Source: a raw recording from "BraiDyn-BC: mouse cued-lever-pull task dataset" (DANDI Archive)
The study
Water-restricted, head-fixed mice learned over 15 sessions to pull a lever after a tone for water, while calcium activity was imaged across the dorsal cortex. The collection was made to relate cortex-wide activity to movement and learning; the mice were also imaged at rest and, after training, under anaesthesia with sensory stimuli.

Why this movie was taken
It is an awake resting-state recording after training day 1, with the mouse sated. No tones or rewards; the lever is free to pull. Male VGluT1-Cre::Ai162 mouse VG1-GC#51, 109 days old, GCaMP6s in excitatory neurons, imaged through intact skull (population signal, not single cells). Olfactory bulbs at top, visual cortex at bottom, left hemisphere on left. Left panel: blue-excited fluorescence, fixed contrast. Right panel: blue minus violet dF/F (brighter = more active), relative to each pixel's 25th percentile in the clip, -4.8% (black) to +28.5% (white); some blood-flow signal may remain on vessels. Clip 0 to 59.4 s, 199 frames about 0.3 s apart, each averaging 9 raw frames; an excerpt chosen without regard to content. Logged: lever pull 45.5-45.9 s; lick contacts 46.0-56.2 and 57.4-58.7 s. Body movement (1 = session average), 2-s means: 0.5-1.1 before 46 s, 0.8-1.4 after. Spatial scale not recorded.

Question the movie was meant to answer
How does activity across the dorsal cortex vary over time and between regions in an awake mouse without task cues, and does it change with spontaneous lever pulling, licking or body movement?

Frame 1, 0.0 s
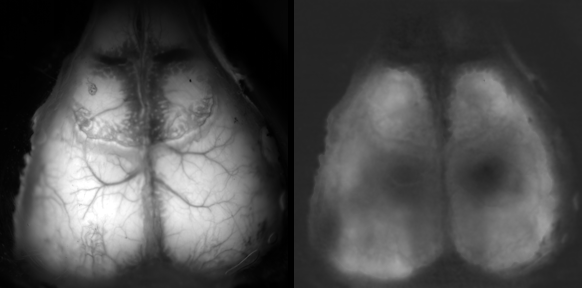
The excitatory neurons of both cortical hemispheres are being filmed as a population, from frontal motor areas behind the olfactory bulbs, through somatosensory cortex, to visual cortex at the back. When these cells fire, calcium enters and GCaMP6s brightens; because the sensor decays over hundreds of milliseconds or more and light scatters through the skull, each point reports the pooled recent activity of many cell bodies and their processes, including axons arriving from elsewhere. In other awake mice, callosal and thalamic connections and shared arousal signals make such activity largely bilateral, and movement often recruits broad areas. Here the mouse is sated and uncued, so the test is how cortex fluctuates on its own and whether a later spontaneous pull and licking alter it.

At the start, the cortex is already moderately active: frontal, lateral and posterior regions sit above their own low reference level. A medial territory behind the frontal areas, probably hindlimb-trunk somatosensory cortex and its parietal border, is quieter on both sides, most deeply on the right, while left posterior cortex, probably visual, is relatively active. Homologous areas therefore match roughly, but not exactly. No pull or lick is logged now, so this pattern probably reflects ongoing internal state or small unlogged movements; one frame cannot separate these.

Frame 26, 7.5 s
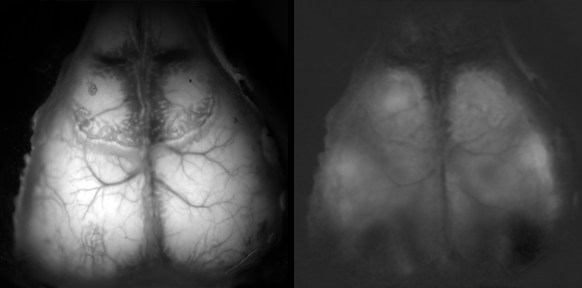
Excitatory neurons alternate between brief surges shared by nearly the whole dorsal cortex and periods when front and back go separate ways, with no pull or lick logged. Surges at 1.2-1.5 s and 3.3 s lift more than 90% of the cortex on both sides, and each is gone within about half a second; between them, near 2 s, most of it dips below reference, then a mainly frontal rise follows at 2.4 s. By 3.9 s frontal and lateral areas are well below reference. Right posterolateral cortex, probably visual and neighbouring association areas, then rises from 4.2 s, and its left counterpart joins about 0.6 s later, so that both peak near 5.1-5.4 s. By 6.3 s visual cortex has dropped as frontal cortex rises, and at 7.5 s frontal and lateral somatosensory cortex are active bilaterally while visual cortex stays low, deepest on the right.

Shared thalamic, callosal or arousal drive could produce the mirrored surges, but the opposed front and back between them, and the right-first posterior rise, argue that one uniform signal does not set the whole pattern. Whisking or other small movements may contribute. The medial quiet zone fills at 1.2 s, reappears at 6.3 s and recovers again, so it is a recurring state; the initial left posterior bias was brief.

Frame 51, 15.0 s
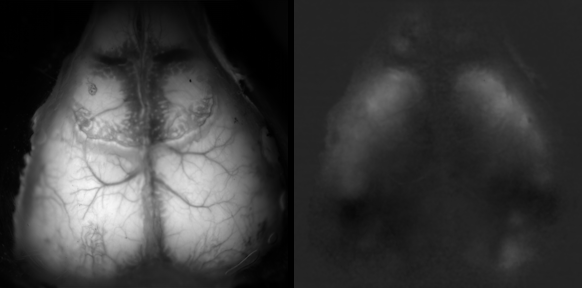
Excitatory neurons surge together twice more, at 7.8 and 10.2 s, and after the second the cortex settles into distinct regional networks, still with no pull or lick logged. The 7.8 s surge recruits visual cortex on both sides; the right side then decays within about 0.6 s, while left visual cortex stays strongly active until about 9 s. Shared bilateral drive therefore does not govern every area: lateralized visual input or a local burst could explain the difference, and in other mice the monocular part of primary visual cortex is among the least bilateral regions (PMC6510533). The olfactory bulbs brighten over these seconds, more on the left, without following the surges; sniffing is a possible cause.

By 11.1-11.4 s the bulbs, lateral cortex and both visual cortices have dropped below reference while a paired midline strip, probably retrosplenial cortex, emerges. It peaks near 12.0 s, then fades as frontal and lateral somatosensory areas rise. Retrosplenial cortex is a default-mode node in rats (PMC9931216), so an internally driven state is one reading of this exchange.

Anterolateral motor and somatosensory cortex, probably including mouth and forelimb areas, then peaks on both sides at 14.4 s and is still active at 15.0 s while medial cortex is quiet. Small unlogged face or limb movements could contribute.

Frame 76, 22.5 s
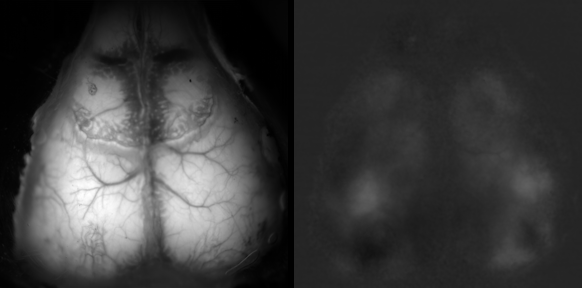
Excitatory activity now alternates between lateral and medial sensorimotor networks without any cortex-wide surge, and again without a logged pull or lick. After a dip at 15.3 s the anterolateral activity returns, spreading into medial frontal cortex and back into lateral somatosensory cortex, probably whisker areas, and frontal cortex peaks on both sides at 17.1 s. It then falls faster on the left: from about 17.4 to 18.9 s left lateral cortex is near reference while the right whisker-area focus stays active, so homologous areas can separate for about a second and a half within a mainly bilateral pattern. At 20.1 s the anterolateral belt is low, mainly on the left, the right whisker focus is still active, and medial frontal and parietal cortex, probably including hindlimb-trunk areas, is active on both sides: the zone that was often silent now takes its turn.

Frontal and somatosensory areas rise together at 21.0-21.3 s while left visual cortex falls below reference and the right stays near it. By 21.9-22.2 s the anterolateral belt lies below reference on both sides, leaving posterolateral foci, probably whisker cortex or its visual border, that strengthen by 22.5 s, with left visual cortex suppressed and part of the right active. Whisking or postural adjustments could drive these shifts, as could spontaneous corticothalamic exchange; the logged data cannot decide.

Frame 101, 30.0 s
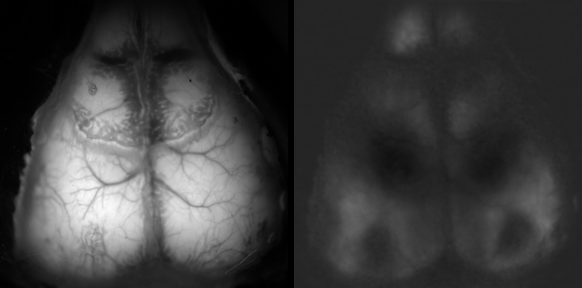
Excitatory neurons across almost the entire dorsal cortex now surge and fall silent together, again and again, with no pull or lick logged. Surges come at 22.8, 24.3-24.6, 25.5, 27.0, 28.2 and 29.7 s, about 1-2 s apart. Each lifts more than 90% of the cortex on both sides, frontal motor cortex by up to 18% dF/F, and lasts about half a second, near the limit of the sensor and frame interval, so the firing may be briefer. After most of them much of the cortex drops below reference, most completely at 27.9 and 29.1 s. The olfactory bulbs do not follow the surges, so a light or whole-head artefact is unlikely.

Large slow swings of this kind are typical of quiet wakefulness in other mice, where thalamic and cholinergic input helps end them (PMC6331430), so a quiet, synchronized state is the likeliest reading. Brief body twitches could also drive them. Hypersynchronous discharges, known in some GCaMP6 lines (PMC5604087), cannot be excluded without electrical recording.

Regional detail survives between and within surges. Lateral somatosensory cortex is deeply low at 23.7-24.0 s, and anterolateral motor areas rise alone at 26.4 s while retrosplenial and right visual cortex are low. Hindlimb-trunk cortex barely joins at 24.3-24.6 and 29.7 s. As the last surge fades at 30.0 s, this hindlimb-trunk territory is quiet, while medial frontal cortex and a belt of probable higher visual areas outlast a dimmer core, probably primary visual cortex.

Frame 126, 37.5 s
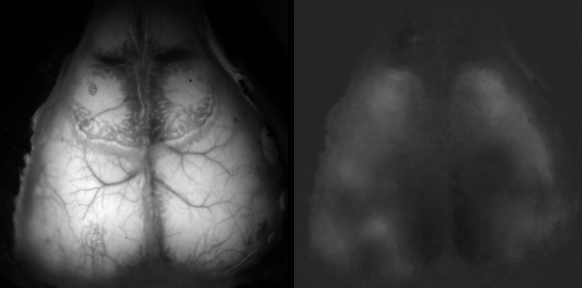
Excitatory neurons fall quiet together across the dorsal cortex for about a second, then return to cortex-wide surging. From 30.6 to 31.2 s some 99% of the cortex lies below reference while the olfactory bulbs stay active, so the fall does not extend to them. This is a longer version of the lows already seen between surges; a brief loss of thalamic or neuromodulatory drive is plausible, and residual blood-flow signal may contribute.

Recovery is abrupt. Left visual cortex leads at 31.5 s, and by 31.8 s every major region is active on both sides. Further surges at 33.0 and 34.5 s again recruit front and back, each fading within about 0.6 s and leaving lows between them, with frontal cortex rising alone at 33.9 s. Repeated recruitment at this pace fits a synchronized network that silences itself and rebounds, though brief postural twitches could pace it too.

The next event, at 35.7 s, is partial: frontal, forelimb and hindlimb-trunk cortex rise while visual cortex stays well below reference, and by 36.3 s only the paired hindlimb-trunk and parietal areas remain above it. By 37.5 s anterolateral motor and face or forelimb cortex rises bilaterally, with an extra left visual focus. Mirrored patterns fit shared thalamic and callosal drive, though a posture shift followed by face movement could produce this last sequence. No pull or lick is logged.

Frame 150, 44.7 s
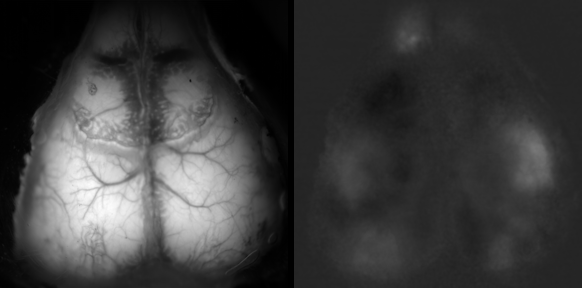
Excitatory neurons surge once more across the cortex, collapse into a deep bilateral silence of sensorimotor areas, and then narrow to a probable whisker network. At 37.8 s nearly the whole cortex is active on both sides, frontal motor cortex most (about 17% dF/F). By 38.7-39.3 s frontal and lateral cortex lies far below reference, while medial parietal cortex and small posterolateral foci are relatively spared early on, so this silence is more selective than the one near 31 s.

No further cortex-wide surge follows by 44.7 s, so the synchronized rhythm has paused while individual networks stay active. Left visual cortex recovers first and strongly, at 39.9-40.5 s, while the right stays at or below reference. Frontal cortex follows, and at 41.1 s frontal, lateral and posterior areas are moderately active around a quiet hindlimb-trunk core.

From 41.4 s activity concentrates in paired lateral foci, probably whisker barrel cortex, linked by a band to medial frontal cortex. Whisker sensory and motor areas are reciprocally connected, and the left olfactory bulb stays bright through 44.7 s; exploring rodents whisk and sniff together (PMC4887653), so an exploratory bout is plausible. The left focus leads and fades first, leaving the right dominant. Medial posterior cortex is meanwhile below reference.

Frontal motor cortex is low at 44.7 s, mainly on the left, so this frame shows no frontal build-up 0.8 s before the logged pull.

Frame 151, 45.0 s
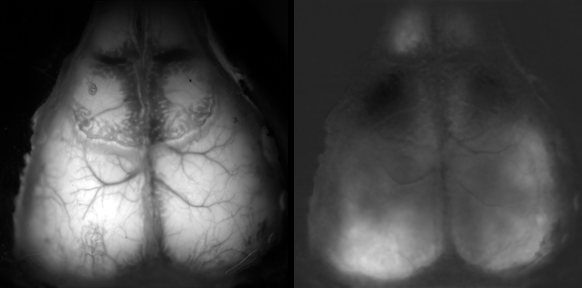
Excitatory neurons across most of the dorsal cortex activate within 0.3 s, about half a second before the logged pull. Left posterior cortex, probably visual and higher visual areas, rises most, to about 20% dF/F in probable visual cortex. Right posterolateral cortex joins more weakly, the right whisker-area focus persists within the rise, and medial sensorimotor and parietal areas lift moderately on both sides. Such a steep rise fits near-synchronous firing across many cells, but speed alone does not mark it as movement-related: surges such as those at 22.8, 27.0 and 37.8 s rose faster with no pull or lick logged.

What differs is the pattern. Those surges were strong in frontal motor cortex, whereas anterolateral frontal cortex now stays at or below reference, more deeply on the left. The activation is therefore not uniform and does not begin as a local motor build-up. An arousal surge or early body movement preceding the pull is plausible. In other mice both engage visual cortex, but the left bias could instead reflect lateralized visual input, as suggested at 8.7 s. The timing alone does not link this rise to the pull.

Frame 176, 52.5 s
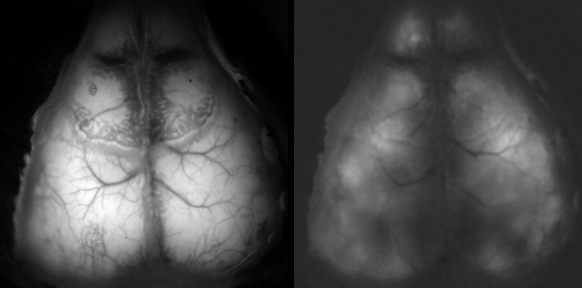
Excitatory neurons across both hemispheres turn on around the pull and, for the first time in this recording, stay on. Earlier surges collapsed within about half a second; now from 47.1 s no part of the cortex falls below reference, and activity averages about 10-12% dF/F until 48 s before easing to half that by 52.5 s. In other mice movement and arousal replace large slow swings with a sustained active state through thalamic and cholinergic input (PMC6331430), so a lasting state change fits, although some slow residual blood-flow signal may add to it.

At 46.2 s, 0.3 s after the pull ends and as licking starts, limb-trunk somatosensory, parietal and posterior cortex are strongly active, most of all left visual areas. Probable forelimb cortex rises equally on both sides, so it shows no one-sided signature of the pulling paw. Anterolateral frontal cortex is near reference until 46.8 s and joins by 47.4 s, after licking has begun. This order fits arousal and sensory feedback better than a frontal build-up, though the signal could miss a small or deep motor command.

Left visual activity fades by 47.4 s, while paired posterolateral foci, probably whisker cortex, are strongest at 47.7-48.6 s, more on the right, so whisking may accompany the licking. Medial posterior cortex then falls close to reference by 52.5 s, but frontal and probable forelimb-mouth areas stay active. Licking continues throughout, so it alone cannot explain the initial surge. The left bulb dims as frontal cortex rises, then recovers, again varying independently.

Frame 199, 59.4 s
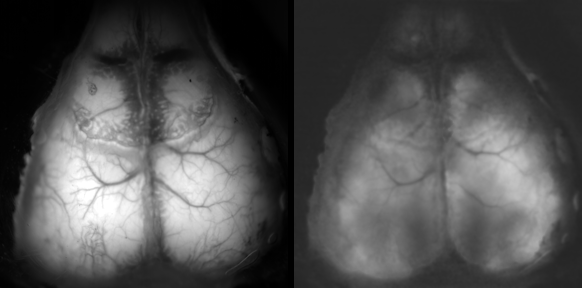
Excitatory neurons keep the whole dorsal cortex above reference, with a lasting anterolateral sensorimotor belt, probably forelimb and mouth areas, through most of the licking. Visual cortex adds a brief event of its own: at 54.0-54.3 s paired, sharply bounded visual areas more than double their signal to nearly 20% dF/F beside quiet retrosplenial cortex, and are back by 54.9 s. Frontal cortex does not rise with them, so a visual input or a saccade-like event is more likely than a new motor command. By 55.8 s a gap in probable whisker cortex, deepest on the right, separates the sensorimotor belt from the remaining visual activity.

At 57.0 s, in the licking pause, frontal and somatosensory activity persists and broadens, yet by 58.2 s, with licking resumed, it is weaker and visual cortex is low. This weakens my suggestion that licking sustains the pattern.

A new rise begins near 58.5 s, around the last logged lick at 58.7 s, and grows quickly. By 59.4 s lateral, medial and retrosplenial cortex are active bilaterally, strongest on the right, while anterolateral frontal cortex stays at its earlier level and the bulbs dim. A postural movement or arousal surge is plausible. Its start overlaps the end of licking, so it cannot be assigned to either, and one bout of each action cannot establish what either contributes.

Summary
Excitatory neurons across the dorsal cortex form linked regional networks, whose pooled firing GCaMP6s reports as calcium signal. Callosal, thalamic and neuromodulatory connections, known from other work, probably explain why most patterns were mirrored across hemispheres.

Before any logged action, two modes alternated. In one, nearly the whole cortex surged on both sides for about half a second and then fell back: at 1.2, 3.3, 7.8 and 10.2 s, then every 1-2 s from 22.8 to 34.5 s and again at 37.8 s, with almost all of it below reference near 29 and 31 s. In the other, from about 11 to 22 s and 40 to 44.7 s, separate networks took turns: probable retrosplenial at 12.0 s, anterolateral sensorimotor at 14.4 and 17.1 s, probable whisker cortex at 41-44 s.

At 45.0 s, half a second before the pull, most areas rose within 0.3 s, led by left visual cortex, while anterolateral frontal cortex stayed low and joined by 47.4 s. Activity did not collapse this time: it stayed above reference through the licking, averaging about 7% dF/F against 2% before. A new rise began near 58.5 s, around the last lick. Arousal or posture changes could drive both late rises.

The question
Partly answered. The movie clearly shows that cortical activity without task cues varies within a second and differs between regions: surges swept nearly all areas with no pull or lick, yet anterolateral cortex was active while medial cortex was quiet at 15.0 s, and posterior cortex was active while anterolateral frontal cortex was low at 45.0 s.

Activity also changed around the pull: brief surges gave way to a sustained active state, as movement and arousal do in other mice (PMC6331430). However, the surges had already paused about 7 s earlier, the rise preceded the pull, frontal activity continued in the lick pause at 57.0 s, and movement was higher after 46 s but coincided with licking. Movement in 2-s means followed cortical activity only loosely before 46 s and cannot be matched to single surges. One pull cannot separate these influences. In a resting recording of another mouse from the same dataset, similar brief surges coincided with 18 of 20 small lever pulls (about 8 expected by chance), so unlogged twitches may accompany them here too.

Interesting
1. The repeated cortex-wide surges may be the large slow swings of quiet wakefulness, accompany twitches, or be hypersynchronous discharges as in some GCaMP6 lines (PMC5604087). The pattern is clear, its cause uncertain. Record cortical field potentials, pupil and body video at full frame rate.

2. Anterolateral frontal cortex was among the strongest areas in many early surges (up to 18%) but spared at 45.0 s and nearly unchanged at 59.4 s. In trained mice orofacial cortex is briefly suppressed to withhold licking (PMC8285666), yet here licking began while this region was still low. Active inhibition or a different source of drive is a guess. Align many pulls and surges, then silence the region's inhibitory neurons.

3. Homologous areas sometimes separated: left visual cortex dominated at 8.7, 40.2 and 45.0 s, and right lateral cortex near 18 s. One-sided input or weakened callosal coupling could explain this. I am fairly confident of the asymmetry, less so of its origin. Record in darkness with both eyes and whiskers filmed, and silence callosal axons.

4. The olfactory bulbs varied independently of cortex, ignoring the surges and staying active during the low near 31 s. Sniffing is a moderate-confidence guess; the left bias may be optical or reflect expression. Record nasal airflow and compare GCaMP expression between bulbs.

